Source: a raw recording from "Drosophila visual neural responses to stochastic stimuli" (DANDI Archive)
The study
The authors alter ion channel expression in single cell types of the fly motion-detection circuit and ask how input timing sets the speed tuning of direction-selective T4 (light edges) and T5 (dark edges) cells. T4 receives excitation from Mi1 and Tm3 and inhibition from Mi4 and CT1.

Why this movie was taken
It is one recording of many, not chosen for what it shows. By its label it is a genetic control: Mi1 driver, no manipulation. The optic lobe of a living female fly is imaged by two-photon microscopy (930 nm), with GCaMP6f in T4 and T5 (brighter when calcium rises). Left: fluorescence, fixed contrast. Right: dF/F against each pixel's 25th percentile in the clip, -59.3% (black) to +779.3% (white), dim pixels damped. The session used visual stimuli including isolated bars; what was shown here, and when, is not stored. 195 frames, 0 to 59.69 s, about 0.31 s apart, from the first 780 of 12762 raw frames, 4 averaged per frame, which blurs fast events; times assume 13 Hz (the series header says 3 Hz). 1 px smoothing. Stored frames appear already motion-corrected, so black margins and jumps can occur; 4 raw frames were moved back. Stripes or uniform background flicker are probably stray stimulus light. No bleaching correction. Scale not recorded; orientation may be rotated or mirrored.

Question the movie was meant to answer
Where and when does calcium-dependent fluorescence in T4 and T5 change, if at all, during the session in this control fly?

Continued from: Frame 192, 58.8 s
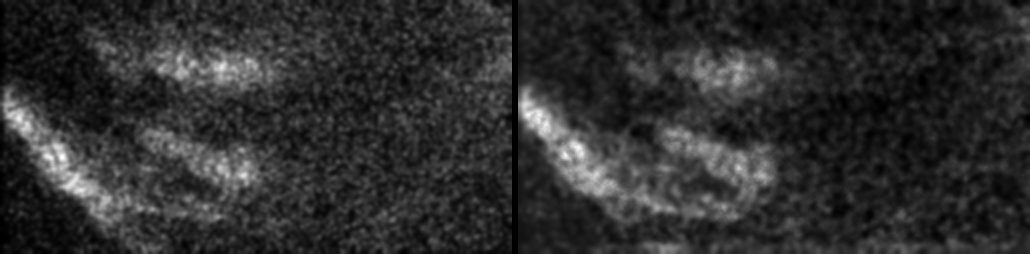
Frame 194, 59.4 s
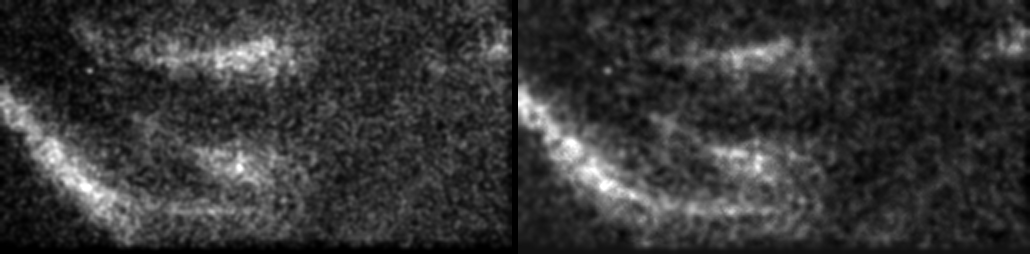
T4 and T5 activity continues inward, leaving the outer columns while the margin stays strongly driven. In the lower band, calcium falls in the outer processes by 59.1 s, leaving a compact inner cluster that softens slightly by 59.4 s. The upper band's peak also moves toward its inner end, and active processes along the lower edge reach further inward by 59.1 s.

Loss of the outer arc with a retained inner cluster closely repeats the sequence near 10 s, at a similar pace: the front reaches the inner end about 2.5 s after the outer columns began, against 2.8 s before. With the light outside the tissue rising again, this strengthens the case for an edge crossing matched columns; staggered local input still fits. The margin does not shift cleanly: its tip remains bright as its lower part strengthens, perhaps through sustained input or slow GCaMP6f decay.

A far-side patch, faint at 58.8 s, becomes distinct, at the same place and about the same delay as the one that appeared at 8.6 s and peaked at 10.2 s, so a second group of columns is probably being driven by the same stimulus. Faint upright strands return only in the sharper 59.1 s frame, so focus largely governs their visibility.

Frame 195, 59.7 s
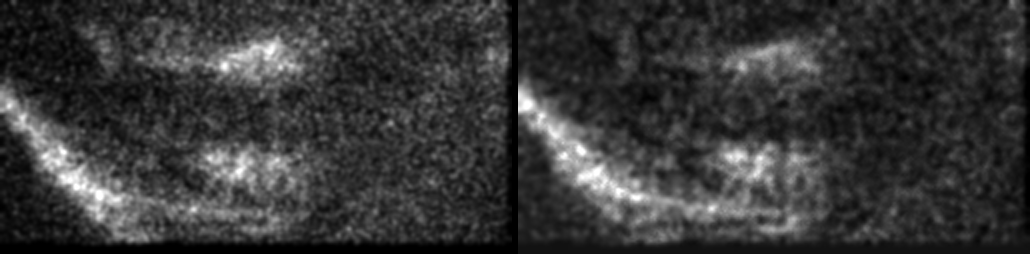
T4 and T5 are still responding when the clip ends, and the recruitment still creeps inward. The lower band gains weaker active processes beyond its inner cluster, which itself stays bright. The strip along the lower edge also strengthens at its inner end, where it lies beneath those processes. The upper band keeps its signal toward the inner end, where its last columns are still at or near their peak. The margin remains strongly active along its length.

Inner ends that stay roughly aligned across layers again fit matched retinotopic columns sharing a drive. Light outside the tissue is still climbing, at about three times its resting level, so a light edge still crossing the screen is the likeliest cause, though the record of the stimulus itself is missing. The far-side patch weakens, so that second group may have been driven only briefly. The tissue shifts slightly in this frame, which may exaggerate the patch's loss and the small inward gain. The response's decay is not recorded.

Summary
T4 and T5 cells compute motion direction from inputs offset in time: T4 from Mi1 and Tm3 excitation against Mi4 and CT1 inhibition, T5 by an analogous comparison for dark edges. GCaMP6f reports the resulting calcium, slowly and smoothed. In this control fly, calcium rises in local groups of processes separated by near silence. Small bursts occupy 0 to 7.7 s. From 8 s two bands and the margin respond together, and the bands' active columns shift inward until about 11 s; a far-side group in another layer follows at 12.9 s and spreads back toward the margin side. Most cells rest from 16.6 s. At 24 to 26 s a row between the two bands, joined by processes above them, responds and travels toward the margin side, followed by bursts at similar depths. The two bands and margin respond inward again from 33 s, peaking near 35.7 s with a slow tail. Weaker responses come at 45.5 s in those layers, at 47.7 to 50 s in the in-between layer, and at 52.3 s on the far side. After silence at 56.3 s, the bands and margin respond inward again from 56.6 s to the end.

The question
Mostly answered for where and when. The bands and margin change at 8 to 13, 33 to 38, 45.5 and 56.6 to 59.7 s; the in-between layer at 12.9 to 15.7, 24 to 26, 28.6, 33 and 48 to 50 s. The quiet 56.3 s frame against 10.8 and 59.7 s shows this best. An even glow, also present outside the tissue, rises at 8 to 14, 33 to 38 and from 57 s, and falls at 21 to 27 and 45 to 51 s. It is probably stray screen light, not calcium. Three other control flies carry the same glow at the same clip times, and in two of them neural activity follows this fly's time course better than any time-shifted comparison (weaker in the third), so the main responses are probably visually driven. The stimulus's position and direction are not stored, T4 is not separated from T5, and speed tuning cannot be read. Durations depend on the assumed 13 Hz, and the bottom border is unreliable.

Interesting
1. Opposite directions of travel use different depths. The two bands recruit columns inward three times (8, 33 and 56.6 s), while the layer between them recruits toward the margin side (12.9, 24 and 48 s); at 33.2 s four depths are active in one frame. Lobula plate layers hold axons with different preferred directions (PMC6361130), so this is probably direction selectivity seen directly. I am fairly sure of the pattern, less of the layer identities. Aligning to stimulus direction, with a layer marker, would test it.

2. The cells respond while screen light changes and fall quiet while it stays bright (16.6 to 19 s). That fits motion detectors rather than brightness detectors. The inward responses coincide with brightening and the row at 24 s with darkening; T4-only and T5-only drivers would show whether light and dark edges are responsible.

3. A strand at 2.2 s drops from an upper tuft, turns, and runs along the lower edge toward the margin. The lower-edge strip may therefore be axons linking terminal layers to the margin, which could hold dendrites or a bundle of neurites. This is a guess; sparse labelling and a z-stack would test it.

